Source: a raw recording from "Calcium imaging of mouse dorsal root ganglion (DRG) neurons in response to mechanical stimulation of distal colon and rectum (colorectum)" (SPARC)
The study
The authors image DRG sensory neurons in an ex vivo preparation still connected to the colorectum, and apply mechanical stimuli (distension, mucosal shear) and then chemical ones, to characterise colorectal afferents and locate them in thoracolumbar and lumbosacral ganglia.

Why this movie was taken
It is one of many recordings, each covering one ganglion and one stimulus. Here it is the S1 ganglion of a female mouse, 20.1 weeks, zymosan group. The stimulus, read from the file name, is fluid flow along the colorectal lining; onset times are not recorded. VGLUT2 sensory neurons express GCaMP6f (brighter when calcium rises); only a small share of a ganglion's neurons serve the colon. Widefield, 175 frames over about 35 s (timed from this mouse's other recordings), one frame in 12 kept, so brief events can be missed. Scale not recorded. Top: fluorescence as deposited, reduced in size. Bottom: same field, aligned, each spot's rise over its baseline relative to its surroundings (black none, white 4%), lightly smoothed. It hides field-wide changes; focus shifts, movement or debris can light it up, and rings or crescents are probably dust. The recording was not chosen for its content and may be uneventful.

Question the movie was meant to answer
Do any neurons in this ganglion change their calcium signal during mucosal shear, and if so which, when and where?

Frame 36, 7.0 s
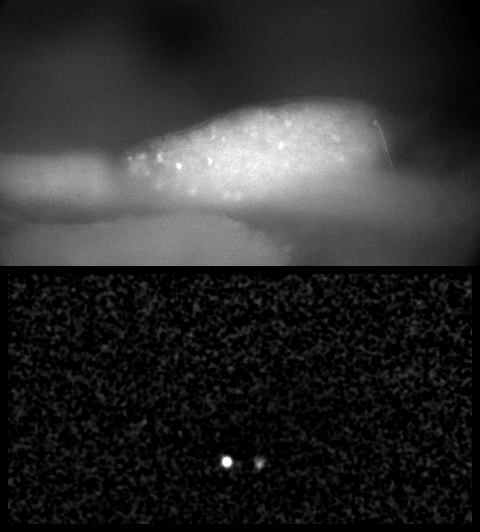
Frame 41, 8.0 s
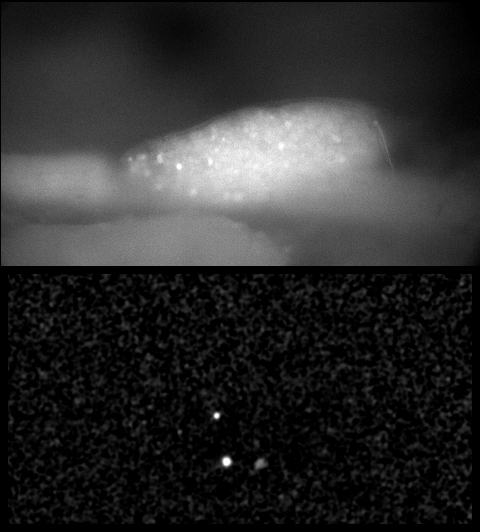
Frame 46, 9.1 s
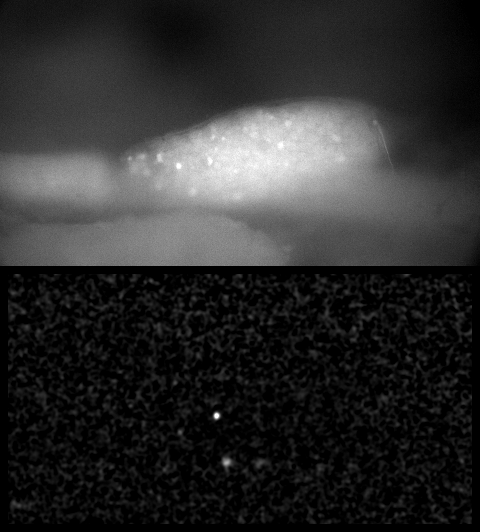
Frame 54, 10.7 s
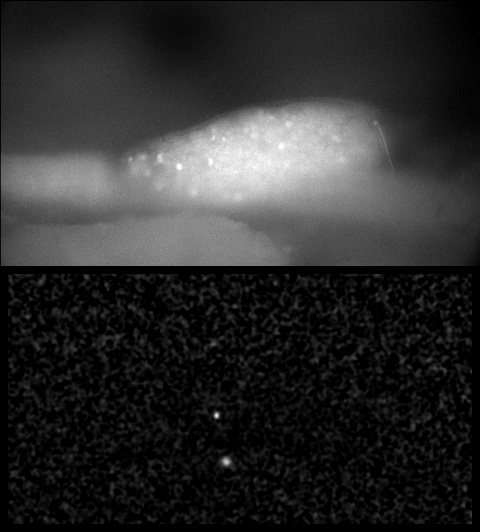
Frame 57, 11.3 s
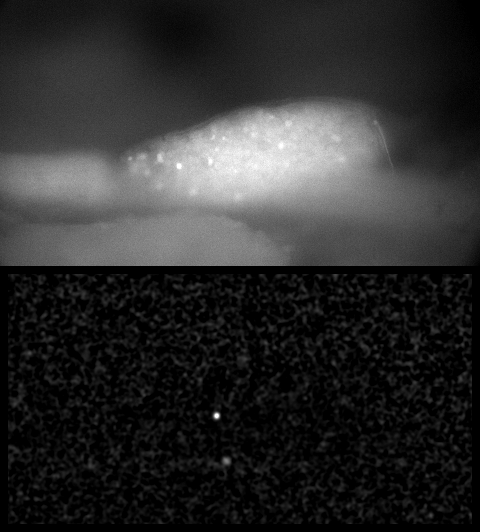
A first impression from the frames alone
The 'spontaneous' upper-margin cell pauses for about 8 s after jolting starts, then fires more regularly until jolting ends. According to the notes it flashes about every 0.6 to 1.2 s before 5 s and has its longest flash at 5.8 to 6.6 s. It is then lost from 6.8 s until about 15.1 s. From there it flashes mostly every 0.6 to 0.8 s to about 27 s, with a gap to 30.2 s once the ganglion is still. The silence covers nearly the whole first wave of activity in the other neurons, and the regular firing starts about when they have gone quiet. Firing before and after flow shows ongoing activity, but this pattern suggests that flow modulates it. A long flash followed by a pause could be a burst with lasting afterhyperpolarisation, unloading of its ending, or (a guess) suppression linked to neighbouring activity. Most analyses look for increases, so a pause in a tonically active afferent would be missed.

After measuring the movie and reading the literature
An active sensory cell pauses during gut flow
In one recording, one already active nerve cell fell silent for about six seconds soon after fluid began moving along the gut lining and then fired in a steady rhythm until the movement stopped, but three other recordings of the cell do not show that the start of a stimulus causes the silence.

The pause is real in one cell and one movie; that the start of flow causes it is not shown. When each recording was shifted in time against its own stimulus, the drop after onset was no larger than chance (P=0.12 over four recordings, P=0.41 over the two shear recordings). In two of four the signal rose instead.

A small soma at the upper margin of this S1 ganglion flashes before any tissue movement, so it has ongoing activity. It gives 5 flashes in the first 5 s, a cluster of 3 soon after jolting begins, and 0 or 1 between 6.8 and 13.0 s, when its signal falls to the noise of control discs. It recovers gradually from about 13.3 s, so the pause is nearer 6.5 s than 8 s. From 15 to 27 s it flashes 18 times in a regular rhythm, apparently 1.5 Hz, and quietens when jolting ends.

Could the processing have made this? The signal is in the raw panel, forms a compact soma-sized spot, and exceeds 217 control discs. In-plane motion and local tissue contrast are the same in the pause and the late phase. Single-spike transients last about 1.3 s in the source paper, so keeping one frame in 12 should not hide all spikes, but it may alias the rhythm. The resting soma is too dim for its own focus to be scored.

Across four recordings the cell switches between active and silent states lasting seconds. The second shear recording has an onset flash, a 13.5 s gap and late firing, but no earlier firing to suppress. One distension recording loses strong firing shortly after first onset; the other does not. A silent state falling near flow onset is therefore the best reading of the pause, about 55%, with stimulus-caused suppression about 30%. The late phase has better support: firing falls at flow end in both shear recordings, joint P=0.02, although only one is significant alone. The rhythm itself is significant in one of four. Neighbour suppression is unlikely. Afterhyperpolarisation and unloading are untested.

The nearest paper opened, PMC6513768, uses the same preparation and scores increases, as does the source paper. Neither mentions such a pause in the passages read. What is left as new is the pattern in this one cell, not a cause or a class of afferent. Repeated flow trials at full frame rate with long no-flow baselines would decide.

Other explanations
1. Pause caused by stimulus onset (afterhyperpolarisation after the burst, or unloading). For: drop beyond controls in 2 of 4 recordings (main, Lyr1 distension). Against: signal rose beyond controls in the other 2 (Lyr1 shear +0.60%, control 99th percentile +0.51; Lyr0 distension +1.11%, control +0.55), onset alignment not significant, burst small. Ring artefacts overlap the site in Lyr0 distension. About 30%.
2. Suppression by neighbouring cells. For: slow correlation with C is -0.23 here and with B and C -0.24 and -0.28 in Lyr1 distension. Against: fires throughout B's second wave; correlation with B -0.02, +0.04, +0.58 and with C +0.32, +0.05 elsewhere. About 5%.
3. Movement, focus, averaging or display. Against: raw signal, controls, equal motion and local contrast in pause and late phase, compact spot. About 5%.
4. Spikes missed by keeping one frame in 12. Against: single-spike transients average 1.31 s in the source paper. About 3%. The same thinning can alias the 1.47 Hz rhythm, so its true rate is unknown.

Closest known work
Nearest opened: PMC6513768 (searched passages): same laboratory and preparation, distension and shear, 791 colorectal afferents scored by increases. Left as new: one cell with ongoing firing, a pause and a late rhythmic phase; its cause is not shown.
PMC7991386 (opened): source method paper, same assay, same difference.
PMC11017743 (opened, passages): spontaneous activity imaged in L4 DRG in inflammation; same readout, but silenced by lidocaine, not a natural stimulus.
PMC5653240 (opened, passages): burst-and-pause firing in fly nociceptors regulated by SK channels; same form, different animal and stimulus.
PMC5409786 (abstract only): GABA signalling inside sensory ganglia; possible mechanism only.
PMC12140901 (abstract only): episodic clustered firing in injured DRG; clustered and injury-linked, unlike this single cell.

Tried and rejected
Display-only artefact: rejected. Motion locking of the late rhythm: rejected. Noise maxima mimicking regularity: rejected by shuffles. In-plane displacement or local defocus during the pause: not supported. Suppression at every stimulus onset: rejected, 2 of 4 recordings rise and alignment P=0.12. Rhythm as a fixed property: not supported, absent in 3 of 4 (P=0.77, 0.08, 0.70). Neighbour suppression: not supported. Both shear files being one trial: not supported, traces and jolts differ. My first T13 scan picked mostly background sites; repeated inside the ganglion with the main movie as positive control, which recovered the known cells.

